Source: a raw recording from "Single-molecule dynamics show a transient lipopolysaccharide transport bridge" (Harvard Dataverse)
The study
The authors label one subunit of the LPS transport machine (LptA, B, C, D or E) and film single molecules by TIRF, which lights only the side of each cell next to the coverslip. The bacteria are inferred to be live Escherichia coli.

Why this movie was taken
It is one of many recordings collected for tracking, with and without induction. Cells carry an arabinose-inducible LptC-LptA fusion; this is the control without arabinose. Yellow to white is labelled LptB, the cytoplasmic ATPase of the inner-membrane complex (subunit inferred from strain number; dye unknown). Blue is cell bodies from one inverted phase-contrast still taken about 55 s earlier and repeated in every frame, so it cannot show change and may be offset. Single panel, 150 frames 0.10 s apart (0 to 15.2 s), the start of a 41 s recording; no stimulus recorded. A spot-rich 30.7 µm crop, 0.080 µm per pixel, smoothed, background-subtracted, with fixed contrast; the brightest objects saturate. No bleach or drift correction. Spots can vanish by bleaching, blinking or leaving the lit zone; some may be dye on the glass.

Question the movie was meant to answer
How do labelled LptB molecules behave in cells without induction of the fusion, for comparison with induced cells?

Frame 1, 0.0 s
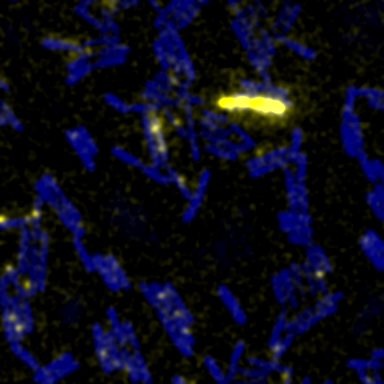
In these *E. coli*, the Lpt machine carries newly made LPS from the inner membrane to the cell surface. Work elsewhere shows that a dimer of LptB, the cytoplasmic ATPase, drives LptF and LptG to extract LPS and pass it to LptC; a periplasmic bridge of LptA then delivers it to LptD/E in the outer membrane. LptB has no membrane anchor of its own, so its motion should report whether it is docked on a complex, and perhaps whether that complex is held by a bridge or drifting in the inner membrane. The experiment follows single LptB molecules without the LptC-LptA fusion induced, as a baseline for induced cells.

At this moment detectable LptB is sparse: most cells show little above background, while a few, in the rafts toward the lower left and lower centre, carry separate spots along their bodies, consistent with one or a few labelled molecules near the coverslip-facing envelope. One rod, about 5 µm long, is saturated end to end, so single molecules cannot be resolved there; it is probably a damaged cell that took up excess dye, or one with unusually high labelling. A single frame cannot separate bound from mobile LptB, nor exclude dye on the glass.

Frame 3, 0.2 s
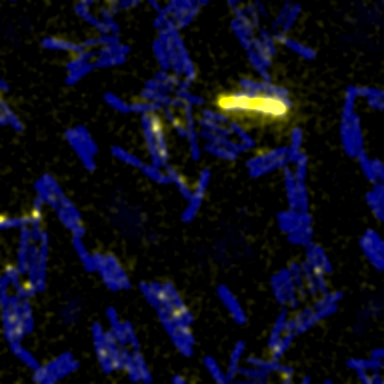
The LptB molecules that stay visible behave as though docked on something large: over 0.2 s the upper spot in the lower-centre raft and several in the left-hand cells remain essentially in place. A freely diffusing cytoplasmic protein of this size would typically cross a micrometre or more in one 0.1 s frame and blur into haze, so these spots are more likely LptB held on inner-membrane LptFG complexes. Unbound LptB could be present but missed for that reason.

One spot in the right-hand group shifts by roughly 0.3 µm, compatible with slow membrane diffusion but close to what noise could produce. Other spots brighten or dim without a trend, so no binding or release can be claimed. This interval is too short to separate bridge-anchored complexes from slowly drifting ones. A steady spot in a gap between the left-hand cells may be dye on the glass, so immobility alone does not prove docking.

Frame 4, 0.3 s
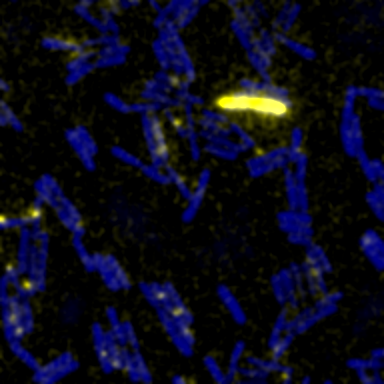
LptB now shows two behaviours side by side. In the lower-centre raft and the left-hand cells, several molecules again hold position, now for about 0.3 s, which strengthens the case for docking on a slow complex, although some could still be dye on the glass. In a cell left of the saturated rod, by contrast, the brighter of two spots disappears within one 0.1 s step, leaving haze along the cell.

That loss could be bleaching, blinking, movement out of the lit zone or release of LptB from its complex; one step cannot decide. The spot about 2 µm further down the cell is not where that molecule went: both have been visible together since the first frame, so they are separate labels, and the lower one stays. The haze may include fast LptB, but also out-of-focus label or cell autofluorescence. In the raft just above, a faint spot at the lower edge, there since the start, also holds its place.

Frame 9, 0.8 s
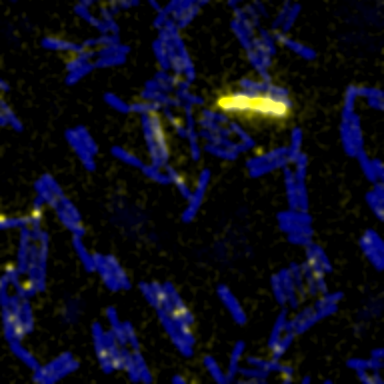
LptB in the cell left of the saturated rod keeps redistributing, while most other visible molecules stay put. The spot near that cell's lower end, present since the start, lasts until 0.5 s; by 0.6 s the spot has faded and diffuse label is stronger toward the opposite end. Stationary autofluorescence alone would not shift this way, so fast, unbound LptB or several membrane molecules probably contribute, though bleaching combined with a new arrival could look similar.

In the right-hand group, a second spot emerges by 0.4 s about 1.2 µm from the first, and both are still there at 0.8 s. It is therefore more likely another LptB molecule docking, drifting into view or leaving a dark state than the first one moving. The lower-centre raft's LptB spots again hold position, extending their slow behaviour to 0.8 s. A spot in the gap below the saturated rod dims and recovers in place, a reminder that flicker alone is not evidence of release and rebinding.

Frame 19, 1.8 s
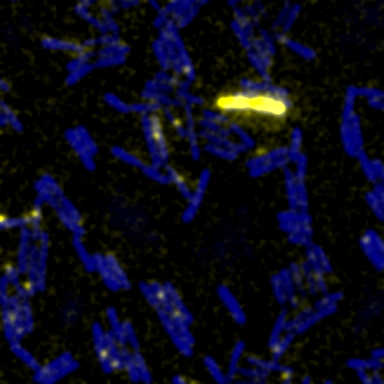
LptB in the cell left of the saturated rod switches between a localized and a spread-out appearance. A spot sharpens out of the haze by 1.0 s, is still there at 1.1 s, has dispersed by 1.3 s, and a spot is back within about 0.3 µm of the same place at 1.8 s. This fits brief docking of fast LptB, or brief slowing of a whole LptB2FG complex, which can be extracted from the membrane intact [PMC8633020]. Blinking or several molecules overlapping by chance could look the same, and the returning molecule need not be the original.

In the left-hand cells, one of two neighbouring LptB spots, bright and still since the start, loses over half its signal abruptly between 1.7 and 1.8 s without travelling, as expected for bleaching or a dark state, though release is possible. The raft's lowest spot at lower centre also fades in place. The upper LptB there and the pair in the lower-left raft hold position to 1.8 s. A molecule appears by 1.3 s at the lower edge of the upper-centre raft and stays within about 0.5 µm, making a real arrival or recovery more likely than noise.

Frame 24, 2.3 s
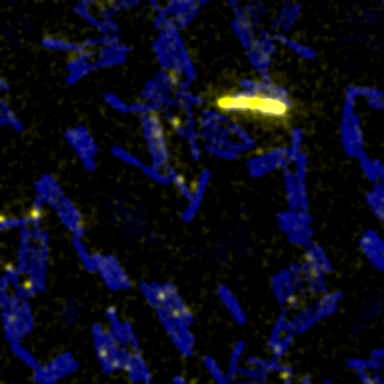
LptB in the cell left of the saturated rod again goes from localized to spread out: the spot is sharpest at 1.9 s, gone one frame later, and haze remains, mainly in the upper half, to 2.3 s. This repeat fits visits to a slow state lasting only a few tenths of a second within a faster pool, whether LptB docks on a complex or a whole complex is briefly held. Bleaching or a dark state could still remove the spot if the haze comes from other molecules.

In the upper-centre raft, the molecule that arrived at the lower edge is lost by 2.2 s. Another appears about 1.4 µm away at 2.1 s while the first is still visible, so they are separate molecules, not one moving. A new spot at a cell tip in the lower-left raft lasts from 2.1 to 2.3 s without travelling, consistent with LptB docking or drifting into view, or dye on the glass.

The upper LptB in the lower-centre raft still holds position, now for 2.3 s, consistent with a long-lived complex, though not proof of a bridge.

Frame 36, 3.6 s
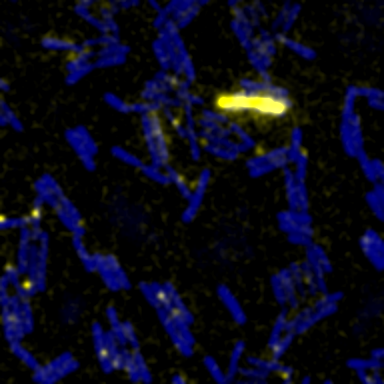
LptB makes short stops at new sites while a few molecules stay put. In the thin cell of the upper-left group, a spot is sharp at 2.8 and 3.0 s, with no comparable spot at 2.6 or 3.2 s. It does not travel measurably, so LptB probably docked briefly on a slow complex, although bleaching or blinking could have ended the signal. In the upper-centre raft, LptB signal sharpens at 2.8 s and fades by 3.2 s, another possible short stay.

Near the upper end of the right-hand chain of cells, a spot is present at 2.6 and 2.8 s, weak or missing by 3.0 s, and back at almost the same place at 3.6 s. Blinking, perhaps of dye on the glass, explains this as well as redocking does.

The cell left of the saturated rod shows only haze, without a clear stop. The upper LptB in the lower-centre raft keeps its place and brightness to 3.6 s. The tip spot in the lower-left raft returns to its site at 2.8 and 2.9 s, then is lost.

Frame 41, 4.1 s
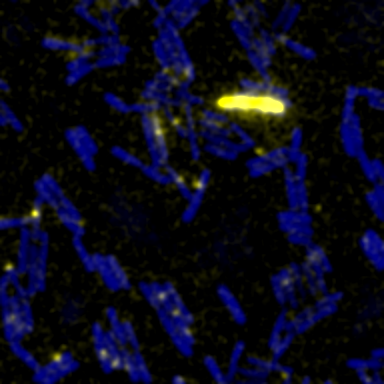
LptB in the cell left of the saturated rod resumes its stops. A spot sharpens out of the haze at 3.9 s, weakens at 4.0 s without leaving and is sharp again at 4.1 s within about 0.3 µm. This fits LptB held on a slow complex for at least 0.2 s, though blinking or chance overlap of several fast molecules remains possible.

Among the V-shaped cells below, a spot sits about 0.3 µm further toward one cell by 3.9 s and stays there to 4.1 s, while its neighbour holds still. That suits slow membrane drift of LptB with its complex, unless a second molecule replaced the first.

Two bright, still spots go out in single steps: one in a gap between the left-hand cells by 3.8 s, one at the outer end of a left-hand cell at 4.1 s. Neither travels, so bleaching or a dark state is likely, and the one in the gap may be dye on the glass. In the right-hand group, a spot present by 3.8 s stays put to 4.1 s, a likely new docking or arrival. The upper LptB in the lower-centre raft holds on.

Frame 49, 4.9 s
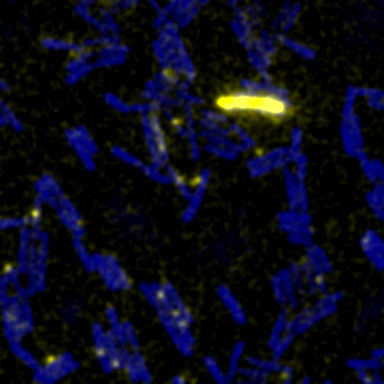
LptB now appears to move as well as stop. In the right-hand group, a spot holds position from 4.4 to 4.6 s, is in between at 4.7 s, and sits about 0.6 µm further along the same cell at 4.8 and 4.9 s, as one molecule drifting in the inner membrane, probably with its complex, would. In the lower-left raft, an LptB spot that had stayed fixed since the start begins to wander by about 0.3 µm from 4.5 s while its neighbour stays still. Fixed dye would not do this; a complex losing a tether might.

In the V-shaped cells, the spot that shifted earlier moves about 0.7 µm by 4.4 s, lingers, dims at 4.8 s and is back nearby at 4.9 s. Its neighbour stays put, so whole-field drift is unlikely, and such wandering fits diffusion better than directed travel.

In the cell left of the saturated rod, LptB signal stays near one place to 4.7 s, brightest from 4.5 s, then gives way to haze. Two molecules at the upper-centre raft's lower edge hold to 4.9 s, as does the upper LptB in the lower-centre raft.

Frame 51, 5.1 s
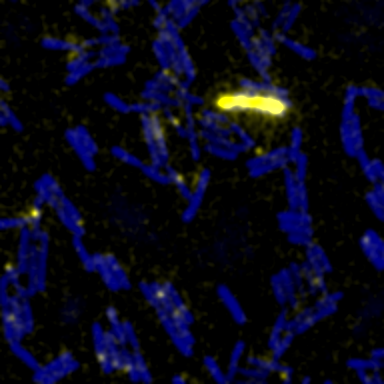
One LptB molecule clearly changes from fixed to mobile while others are lost or hold. In the lower-left raft, the spot that began to wander moves about 0.3 µm between 5.0 and 5.1 s while its steady neighbour stays put. It keeps its label as it moves, so this is neither bleaching nor LptB dropping into the cytoplasm; a complex drifting in the inner membrane, perhaps no longer held by a bridge, is a better fit.

Between the arms of the V-shaped cells, the spot that had returned by 4.9 s dims at 5.0 s and is only a faint smear at 5.1 s, whereas its neighbour stays put. Focus loss is therefore unlikely; faster motion, blinking or bleaching could each explain it. A bright spot at the edge of the bottom-left cell pair also fades without much travel, and may be LptB or dye on the glass.

In the cell left of the saturated rod, haze shifts toward the upper half without a clear stop, as expected for mostly fast LptB. The upper LptB in the lower-centre raft still holds, now for 5.1 s.

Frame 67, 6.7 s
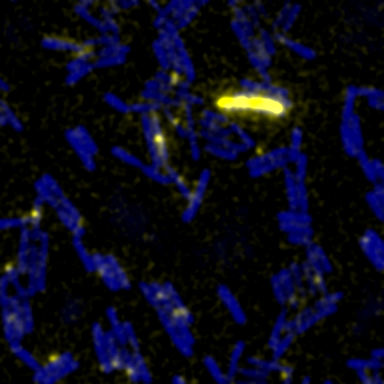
LptB in the cell left of the saturated rod now makes its longest apparent stop so far. A compact spot stands out at 5.8 s and is present in every frame to 6.7 s, when it lies about 0.5 µm further down the cell. That slow, unbroken shift suits one LptB riding with an inner-membrane complex, which would not need a bridge fixed in place, though successive molecules stopping nearby could look similar.

The freed molecule in the lower-left raft pauses about 0.6 µm from its old site from 5.2 to 5.8 s, then moves on and fades by 6.1 s, more than 1 µm from where it started. It may have been caught briefly by another slow structure.

Shorter stays recur. In the small raft upper-left of the lower-centre raft, a spot is bright from 5.9 to 6.2 s and haze by 6.7 s. At the edge of the bottom-left pair, signal is back near its earlier site from 5.7 to 6.1 s and again from 6.3 s. In the lower-centre raft, a molecule nears a steady one and almost merges with it at 6.7 s; the upper LptB is unchanged.

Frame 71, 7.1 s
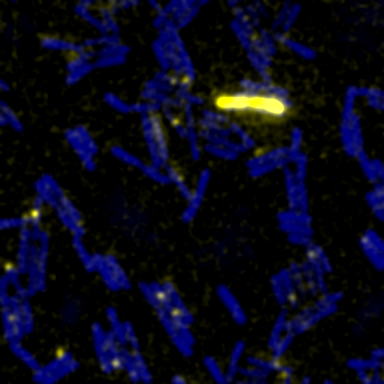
LptB in the cell left of the saturated rod ends its long stop in about 0.2 s: the compact spot at 6.7 s has elongated and shifted down the cell by 6.8 s, and only haze remains from 6.9 s. That looks like LptB becoming mobile, either leaving its slow complex or moving off with it, although bleaching over a fast pool would also fit.

In the upper-centre raft, signal at a long-occupied site brightens at 6.7 s and broadens at 6.9 s; at 7.0 and 7.1 s two spots are about 1 µm apart. The steady LptB has kept its place, and a second molecule, first overlapping it, has probably moved away.

In the right-hand group, a spot seen to 6.9 s is gone at 7.0 s. Another, about 2 µm away, is compact at 7.0 and 7.1 s; it was faintly visible at 6.9 s beside the first, so it is a separate LptB arriving at a site visited shortly before.

The spot at the edge of the bottom-left pair shifts about 0.6 µm, mostly by 6.8 s, then holds, so fixed dye seems less likely. The upper LptB in the lower-centre raft holds to 7.1 s.

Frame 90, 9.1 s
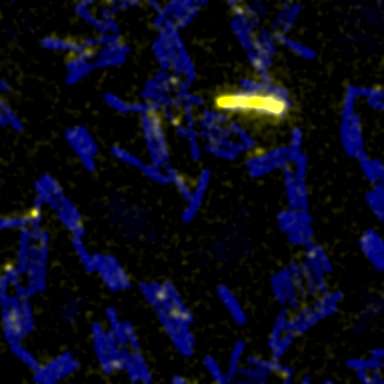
LptB is now seen gathering out of haze in a second cell, so the pattern is not peculiar to the cell left of the saturated rod. Near the lower end of the group above the rod, signal is a streak along the cell at 8.8 s and a compact spot at 9.1 s. That suits fast LptB docking on a slow complex, though overlap of several molecules remains possible. In the cell left of the rod, weak stops show at the lower end near 8.0 s and the upper end at 8.5 s, and haze otherwise dominates.

The LptB that arrived in the right-hand group at 7.0 s stays at the same place to 9.1 s. Arrival followed by two seconds of rest is what capture on a slow complex should look like, although a dye molecule leaving a dark state could match it.

In the upper-centre raft, one of the paired spots stays bright to 7.9 s and is lost by 8.2 s, while its neighbour holds its place to 9.1 s. At the bottom-left pair, the spot is lost by 7.3 s, returns close to its old site from 8.1 to 8.7 s and again shifts about 0.4 µm, which blinking of fixed dye would not produce. The upper LptB in the lower-centre raft holds to 9.1 s.

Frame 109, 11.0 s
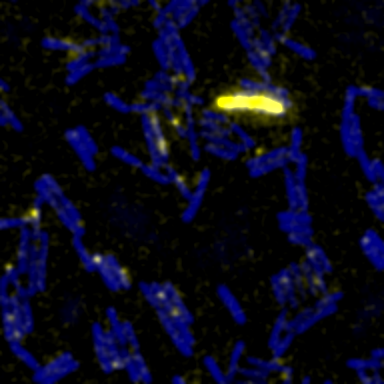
LptB in the cell left of the saturated rod gathers again, now near the cell's lower end and for longer than the stop near 6.5 s. Signal shifts toward that half by 9.4 s, is compact by 9.7 s and stays detectable in every frame to 11.0 s, dimming near 10.4 s while another spot shows near the opposite end. After 10.7 s it drifts about 0.5 µm back up the cell and stretches. This unbroken, slowly moving signal suits LptB held on a drifting complex better than repeated release and redocking, although several molecules could share the site. A neighbouring spot just outside the cell holds still, so stage drift is not the cause.

In the small raft upper-left of the lower-centre raft, a spot appears at 10.9 s and a second about 2.3 µm away at 11.0 s; they may be new dockings but must persist to count. A tip spot in the lower-left raft, seen from 9.3 to 10.1 s, is lost. In the lower-centre raft, another LptB stands about 1.3 µm from the upper one by 10.7 s, and the upper one holds to 11.0 s. The right-hand LptB that arrived at 7.0 s also stays.

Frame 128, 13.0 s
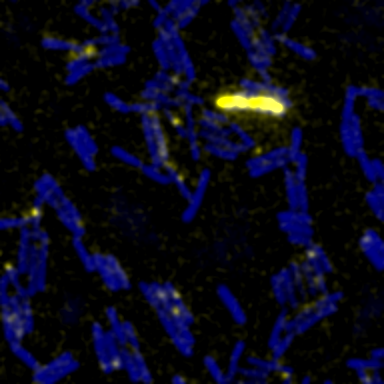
LptB in the cell left of the saturated rod returns mostly to its spread-out state. The stretched signal at 11.0 s weakens by 11.2 s, a spot re-forms at the lower end, clearest at 11.7 and 11.8 s, and haze alone remains from about 12.2 s. Label in this cell also falls by roughly a quarter after 12 s, so bleaching may be reducing the number of visible stops.

Short stays occur elsewhere. In the raft just below the rod, a spot holds its place from 11.7 to 12.9 s and is lost by 13.0 s, as expected for LptB pausing on a slow complex or passing through a dark state. Near the lower end of the group above the rod, LptB gathers again from 11.6 to 12.6 s. In the small raft upper-left of the lower-centre raft, one candidate docking is gone by 11.3 s; the other lasts to 11.8 s.

In the lower-centre raft, a second spot stays about 1.1 µm from the upper LptB, resolved from it, so they are separate molecules; the upper one holds to 13.0 s. A spot in the upper-left group is sharp at 12.0 s, lost at 12.3 s and back in place by 12.6 s, which blinking explains as well as redocking.

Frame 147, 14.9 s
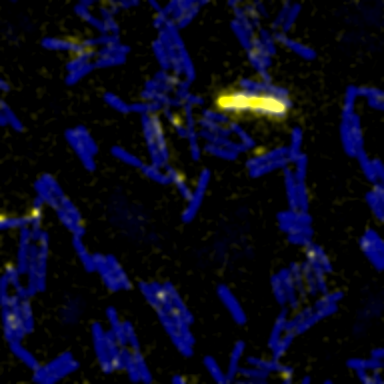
LptB continues its brief stops, while its fast pool again dominates the cell left of the saturated rod. There the haze strengthens in the upper half at 13.6 s, stretches down the cell by 14.3 s and favours the upper half again at 14.9 s, without a clear stop. Stationary autofluorescence would not shift like this.

Slower stays appear elsewhere. Near the lower end of one V-shaped cell, a spot absent at 13.0 s appears at 13.1 s, wanders within about half a micrometre to 14.6 s, shifts further and fades by 14.8 s, as slow membrane drift would look. In the upper-left group, a spot sharp at 13.9 and 14.4 s slides almost 1 µm by 14.7 s and is gone by 14.8 s, consistent with LptB becoming mobile before its signal ends. At the outer end of a left-hand cell, signal returns in one step at 14.0 s within about 0.2 µm of the site lost at 4.1 s and with the same brightness, so the label probably left a long dark state; redocking is less likely.

In the lower-centre raft, the second spot is lost after 14.0 s. The upper one, resolved from it throughout, is still within 0.1 µm of its starting place at 14.9 s.

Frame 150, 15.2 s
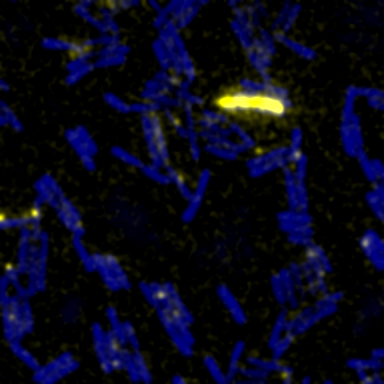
LptB ends this stretch in the same mix of states: a diffuse, probably fast pool, brief stops and a few slow sites. In the cell left of the saturated rod, haze shifts along the body without a clear stop. In the right-hand group, the upper LptB that arrived at 7.0 s dims somewhat at 15.1 s but is still compact and in place at 15.2 s, about eight seconds on one site. Spots lasting one frame elsewhere in that group are too brief to call docking.

At the tip of the far-right cell, a weak spot strengthens by 15.0 s and holds to 15.2 s. That tip carried a spot until 13.1 s, so reuse of a site, or recovery from a dark state, is likelier than first docking there. Another spot, where cells meet below the rod, appears only at 15.2 s. The brightest LptB site in the lower-centre raft persists.

Without induction, then, LptB probably exchanges between fast and slow states. Whether slow sites are bridge-anchored needs tracking and comparison with induced cells.

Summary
In *E. coli*, work elsewhere shows that LptB powers LptFG to extract LPS from the inner membrane and send it along a periplasmic LptA bridge to the outer membrane. LptB has no membrane anchor, so slow spots probably report LptB docked on inner-membrane complexes, while haze probably includes fast, unbound LptB. LptB2FG can be extracted from the membrane intact [PMC8633020], so a spot may also report a whole complex being held or let go.

Both appearances coexist throughout. The cell left of the saturated rod alternates between haze and compact spots: stops of a few tenths of a second near 1.0 and 1.9 s, then longer ones at 3.9–4.7, 5.8–6.8 and 9.5–11.1 s, the last two drifting by 0.5 µm or more, and mostly haze after 12 s. Similar gathering appears above the rod near 9 and 12 s. One LptB in the lower-left raft stays fixed for 4.4 s, then moves more than 1 µm before fading by 6.1 s; one in the right-hand group arrives at 7.0 s and stays to 15.2 s. The upper site in the lower-centre raft is occupied in every frame at steady brightness within about 0.1 µm. Label on cells other than the saturated rod falls by about a third over the 15 s, probably by bleaching.

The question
Partly. Without induction, visible LptB probably divides among a fast pool, brief stops and a few slow or long-lasting sites. The haze-to-spot changes at 0.8–2.3, 5.7–6.9 and 8.8–9.1 s support exchange; the fixed-to-mobile change at 4.5–6.1 s shows that a slow site can be left with the label still on; the lower-centre raft supports persistence. The 0.1 s frames blur fast molecules, and bleaching or blinking can imitate release, so bound fractions and dwell times cannot be read off. Three spots in gaps between cells last the whole movie with the same jitter and steadiness as those on cells, and another uninduced recording shows fixed spots on bare glass, so persistence cannot establish docking, let alone a bridge. The effect of induction cannot be judged without tracks from matched induced cells: recordings differ in background and bleaching.

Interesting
1. *Recurring sites.* A spot at the far-right cell's tip is present from the start, drops out at 13.1 s and is strong again at 15.2 s. One at the outer end of a left-hand cell goes out in one step at 4.1 s and returns in one step at 14.0 s, equally bright. Stable complexes may reload LptB, but for such equal steps a dark state is more likely. Test with fixed cells and two-colour LptB/LptF imaging.

2. *Fixed LptB set free.* The lower-left molecule's change from rest to drift could be a complex losing its bridge. Confidence is low to moderate: it is one event. Test by tracking LptB with LptA or LptD in two colours, with faster exposures and bleaching-corrected dwell times, and with LptB mutants defective in LptFG binding or ATP hydrolysis.

3. *Unequal cells.* One rod stays saturated while most cells are nearly dark. The difference is clear, its cause is not: damage with dye uptake, or high LptB labelling. Test with a viability stain and unlabelled-strain and dye-only controls.

